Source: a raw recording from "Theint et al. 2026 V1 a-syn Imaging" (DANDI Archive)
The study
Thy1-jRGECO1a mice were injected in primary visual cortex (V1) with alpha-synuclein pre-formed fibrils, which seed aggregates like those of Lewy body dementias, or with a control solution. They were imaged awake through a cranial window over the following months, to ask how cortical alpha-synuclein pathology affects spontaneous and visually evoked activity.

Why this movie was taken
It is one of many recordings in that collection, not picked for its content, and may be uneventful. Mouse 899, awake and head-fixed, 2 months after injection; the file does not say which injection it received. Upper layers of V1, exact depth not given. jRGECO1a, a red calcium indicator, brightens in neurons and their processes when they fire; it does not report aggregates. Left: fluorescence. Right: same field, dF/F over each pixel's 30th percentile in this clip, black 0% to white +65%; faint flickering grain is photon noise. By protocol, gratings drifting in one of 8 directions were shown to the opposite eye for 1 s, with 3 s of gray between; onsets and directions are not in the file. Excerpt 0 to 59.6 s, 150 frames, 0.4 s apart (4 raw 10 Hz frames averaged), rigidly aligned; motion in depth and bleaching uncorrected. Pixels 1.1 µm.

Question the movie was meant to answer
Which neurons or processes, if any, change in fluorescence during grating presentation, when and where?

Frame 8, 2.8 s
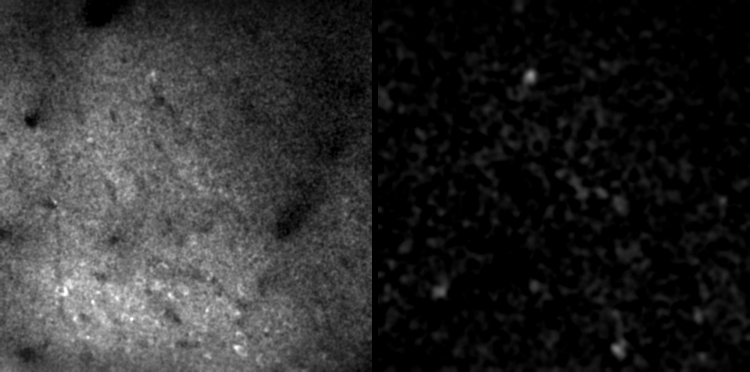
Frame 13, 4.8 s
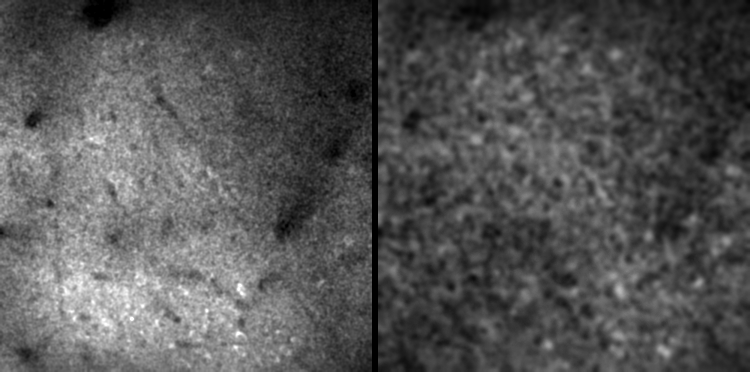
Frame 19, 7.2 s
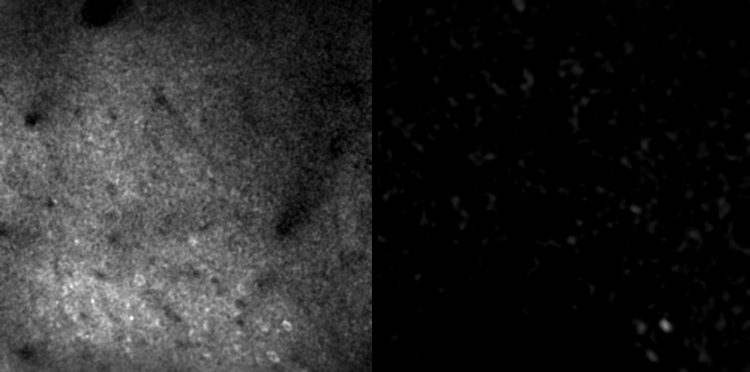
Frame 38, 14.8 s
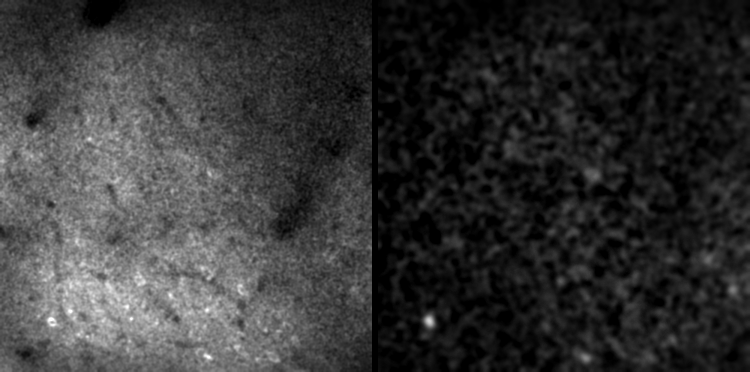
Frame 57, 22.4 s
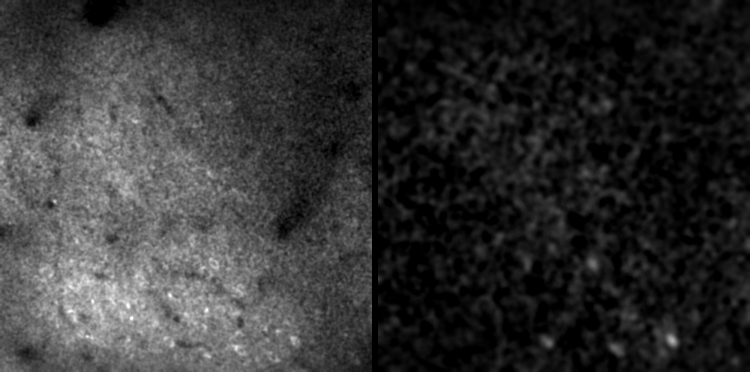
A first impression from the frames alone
Several cells and one broad neuropil rise recur about 32 s apart, the length of eight 4 s grating cycles. Frames and notes: the edge cell bursts at 12.8 s and again at 44.8 s. The top pair is raised at 25.2 s and at 56.8 to 57.2 s. The soma below the trunk fires at 27.2 and 58.8 s. The lower-edge neuron and an upper source are active together at 2.4 and 34.0 s. Neuropil rises at 24.8 and 56.8 s. All these gaps are 31.6 to 32.0 s. Inference: if the 8 directions ran in a fixed order, 8 x 4 s = 32 s would bring the same direction back, so these may be direction-tuned responses caught twice. The notes tested only the 4 s lock, which hides tuning. Against it: the lags were chosen after the fact, several of these cells also fire at other times, and the strong pair at 20.0 s and the soma at 12.4 s show no clear 32 s repeat. Only events before about 27.6 s can be tested here.

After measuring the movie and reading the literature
Same brain cells fire again 32 seconds later
In recordings from two of four mice clearly, and a third less so, some visual cortex cells fire again 32 seconds later, most simply because eight moving striped patterns were shown in the same order each round; in this particular movie the effect is weak.

Visual cortex neurons often prefer certain grating directions. If gratings come in a fixed order, such cells should fire again one cycle later. Eight directions at 4 s each (record) predict 32 s. The first reader noticed gaps near that value after the fact, so I tested the whole population. Three things could not be tested: there is no stimulus log, no behaviour, and no footage beyond 60 s.

In this movie the recurrence is present but weak. The pattern of active cells resembles itself most at 32.0 s among all lags of 6 s or more, also in a grid of points blind to activity, and after each cell's 4 s rhythm is removed (p=0.011). Yet only 9 of 98 cells pass individually where about 5 would by chance, and 8 of 81 events repeat, against 6 of 93 at 28 s. The repeating events share no phase of the 4 s cycle, as grating responses should. The top pair and edge cell fit the phase where the excess lies; the soma at 27.2 and 58.8 s and the lower-edge neuron do not, and may be coincidence. The edge cell and lower-edge neuron also fire at several other times. The neuropil rise should be dropped: its peaks match many others.

Other movies make the stronger case. In mouse 342, 39 of 194 cells pass at 32 s (about 10 expected), and many of the same somata light in frames 64 to 66 and 144 to 146. In the second 2-month movie of mouse 899, 14 of 43 pass; at 5 months, 20 of 123; in mouse 649, 28 of 217, though its population test is only p=0.086. In these four, repeating events share a phase. Mouse 308 shows nothing (8 of 141). So the claim covers two of four mice clearly. A 16 s excess, significant in only two movies, hints at 45 degree steps, since the opposite direction shares an orientation.

Frame averaging, alignment and excerpting have no 32 s period, and lateral motion and brightness show none. Arousal is unlikely but was not measured.

What is seen is recurrence at the predicted interval. Fixed order and tuning are inferred, and the paper could not be opened, so it may simply state the order. The nearest paper I opened used sequential directions in awake mouse V1 (PMC9789112), and tuned responses in this mouse line are established (PMC6181368). The result is ordinary visual physiology. Its use is practical: the missing cycle can be partly recovered from images. It says nothing about alpha-synuclein, since injection identity is not given.

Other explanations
1. Chance coincidence picked afterwards. For: in this movie 9 of 98 cells, 8 of 81 events, no common phase. Against: the predicted lag still peaks in a grid blind to activity, and in other movies. About 0.2 for this movie as a whole, below 0.01 for the dataset; likely for the soma and lower-edge neuron.
2. Periodic artefact (motion, focus, laser, processing). For: depth motion is uncorrected. Against: lateral shift and whole-field brightness are not special at 32 s. About 0.02.
3. Internal rhythm, running or arousal. For: uneven global rises; behaviour was not available to test. Against: population mean removed, same 32.0 s in two mice. About 0.03.
4. Non-specific response to every grating. For: a 4 s lock exists in several movies. Against: 32 s survives removal of each cell's 4 s mean. About 0.03.
5. Random direction order. For: mouse 308 shows no 32 s peak. Against: it would spread recurrences over many lags; lag 8 stands alone in 342 and the second 899 movie. About 0.04 for the two clear mice.

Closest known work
PMC9789112 (opened in passages), nearest: Shank3 mouse V1, awake, GCaMP6f. Same: eight drifting directions in sequential 45 degree order with gray between, tuned responses averaged over repeats. Differs: 4 s gratings, 10 s gray, other indicator and disease model, known stimulus times. What is left as new: only recovery of the likely cycle in this dataset without a log.
PMC6181368 (opened in passages): Thy1-jRGECO1a mice. Same: tuned V1 cells, eight directions, 5 trials. Differs: anesthetized for these tests.
PMC8643497 (opened in passages): cortical dysfunction in vivo after alpha-synuclein seeding. Differs: striatal injection; no grating work in the passages returned.
PMC4040453 (not opened, abstract opening only): variable population responses in mouse V1. Differs: stimulus known.
PMC12324519 (source): could not be opened.

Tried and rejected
Needed but impossible here: stimulus log, direction identity, running or pupil data, and raw frames outside the 60 s clip. Only events before about 27.6 s can repeat inside it. First lag test with independent circular shifts rejected: each cell's own autocorrelation makes its z values mirror between 28 and 32 s; replaced by block permutation. First control script failed, rerun in a check. Added on review: per-cell counts, event-repeat fractions and cycle phase in all six movies, which strengthened the dataset claim and weakened it for the named cells here. Neuropil tests at whole-field and 40 px scale: no special 32 s peak. Processing: 4-frame averaging only sets the 0.4 s grid, rigid alignment and resizing have no 80-frame period, and my traces use the left panel, not the 30th-percentile panel. Excerpting to 60 s limits power, leaving seven trial pairs. Per-cell p values are uncorrected.

